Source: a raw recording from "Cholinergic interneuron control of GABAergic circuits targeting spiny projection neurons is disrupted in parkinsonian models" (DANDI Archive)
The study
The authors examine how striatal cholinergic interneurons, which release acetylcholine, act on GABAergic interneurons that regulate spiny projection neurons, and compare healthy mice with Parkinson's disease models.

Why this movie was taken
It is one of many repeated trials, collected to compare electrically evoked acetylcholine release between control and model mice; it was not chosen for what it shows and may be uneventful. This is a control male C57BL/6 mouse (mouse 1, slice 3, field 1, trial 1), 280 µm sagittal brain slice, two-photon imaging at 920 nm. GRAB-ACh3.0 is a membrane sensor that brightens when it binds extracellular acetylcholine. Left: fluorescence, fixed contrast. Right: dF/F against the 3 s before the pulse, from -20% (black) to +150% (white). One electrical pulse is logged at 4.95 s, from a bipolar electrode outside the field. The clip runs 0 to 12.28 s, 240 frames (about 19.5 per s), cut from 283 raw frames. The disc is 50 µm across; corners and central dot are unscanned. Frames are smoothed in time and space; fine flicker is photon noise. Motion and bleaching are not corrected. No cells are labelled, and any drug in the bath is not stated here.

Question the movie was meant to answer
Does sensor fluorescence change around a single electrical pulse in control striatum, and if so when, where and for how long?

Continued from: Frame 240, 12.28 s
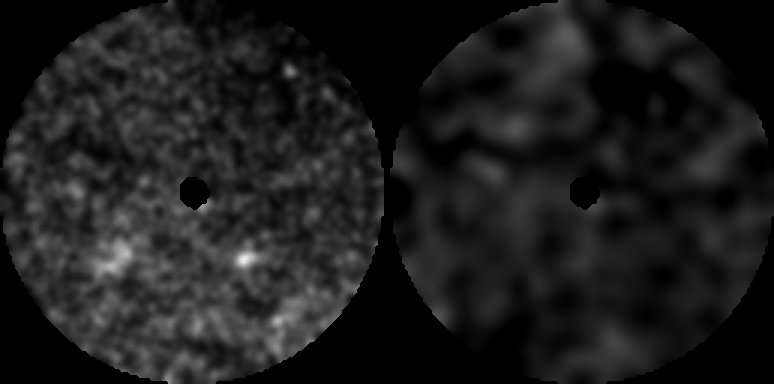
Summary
Striatal cholinergic interneurons spread dense axons through the neuropil. Acetylcholine from these axons acts on nicotinic and muscarinic receptors until acetylcholinesterase removes it. GRAB-ACh3.0 showed no clear release event from 0 to about 4.8 s, apart from a faint 3% lift near 3.3 s that cannot be assigned. Scattered or tonic release could have been hidden in the noise and baseline.

Around the 4.95 s pulse, the sensor brightened across most of the patch, reaching about 77% above baseline at 5.04 s. This near-simultaneous rise suggests that many terminals released together, probably because the pulse depolarised their axons. The middle led the rim by less than a frame, probably because of the scan order. The signal was near half its peak by 5.24–5.29 s, about 5% at 5.96 s, and at baseline by about 6.2 s. The fall was not one steady decay: it slowed through about 5.2–5.5 s and then quickened, which fits a brief release plus slow clearance or a little continuing release.

A second, much smaller field-wide rise followed. It began near 6.9 s, peaked at about 8% at 7.7 s, flickered up again at 9.3 s and was gone by about 9.9 s. It was strongest where the pulse response had been strongest, so weak, unsynchronised release is likely, though a slight change of focus cannot be excluded. The level then sagged to 3–5% below baseline by the end, probably through bleaching.

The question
Yes, sensor fluorescence changes around the pulse, and this trial answers the main question clearly. The neuropil is quiet at 0.00 s, brightens broadly at 4.93 s, peaks near 5.04 s, is fading at 5.24 s and is close to rest at 5.96 s. The response covers nearly the whole 50 µm patch and remains visible for about a second. One area beside the centre responds most, at about 115%, and two compact areas respond least. At 7.50 s a weak late rise is under way, and at 12.28 s the neuropil is quiet.

The answer is only partial for fine timing and cause. Smoothing places the first rise slightly before the logged pulse, so latency cannot be measured. The link between the pulse and the late rise is unknown. The duration combines the sensor's kinetics with acetylcholine's own clearance. One trial cannot establish what is typical of control striatum.

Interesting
1. The response halves in about 0.26 s here, and in 0.31 s in another slice from this mouse, but in about 0.15 s in two recordings from another control mouse and one from a model mouse. Sensor unbinding alone is therefore unlikely to set the pace. Slower hydrolysis or continuing release is probable; confidence is moderate, as few recordings were compared and bath conditions are not stated. In other slices, a drug that inhibits acetylcholinesterase prolonged the decay of this sensor's signal [PMC13449880]. Partial enzyme block, and sensor off-kinetics after a brief acetylcholine puff, would test it.

2. No dip follows the response, although cholinergic interneurons can pause after synchronous activation. Instead a weak rise appears about 2 s after the pulse and lasts about 3 s. I am fairly confident that the fluorescence rose, less so that it was acetylcholine, and not at all that the pulse caused it. Trials without a pulse, interneuron recordings, tetrodotoxin and focus monitoring would separate these.

3. One area beside the centre, with fine sensor-bearing processes, was strongest after the pulse and rose again at 7.5–8.4 s and at 9.3 s. It may be a cluster of active release sites or simply membrane rich in responsive sensor. The two weakest areas, one at the edge of a dark gap and one bright at rest, probably hold little responsive sensor rather than poor release; confidence is moderate to low. Averaging repeated trials, applying saturating acetylcholine and labelling cells and axons would distinguish these.

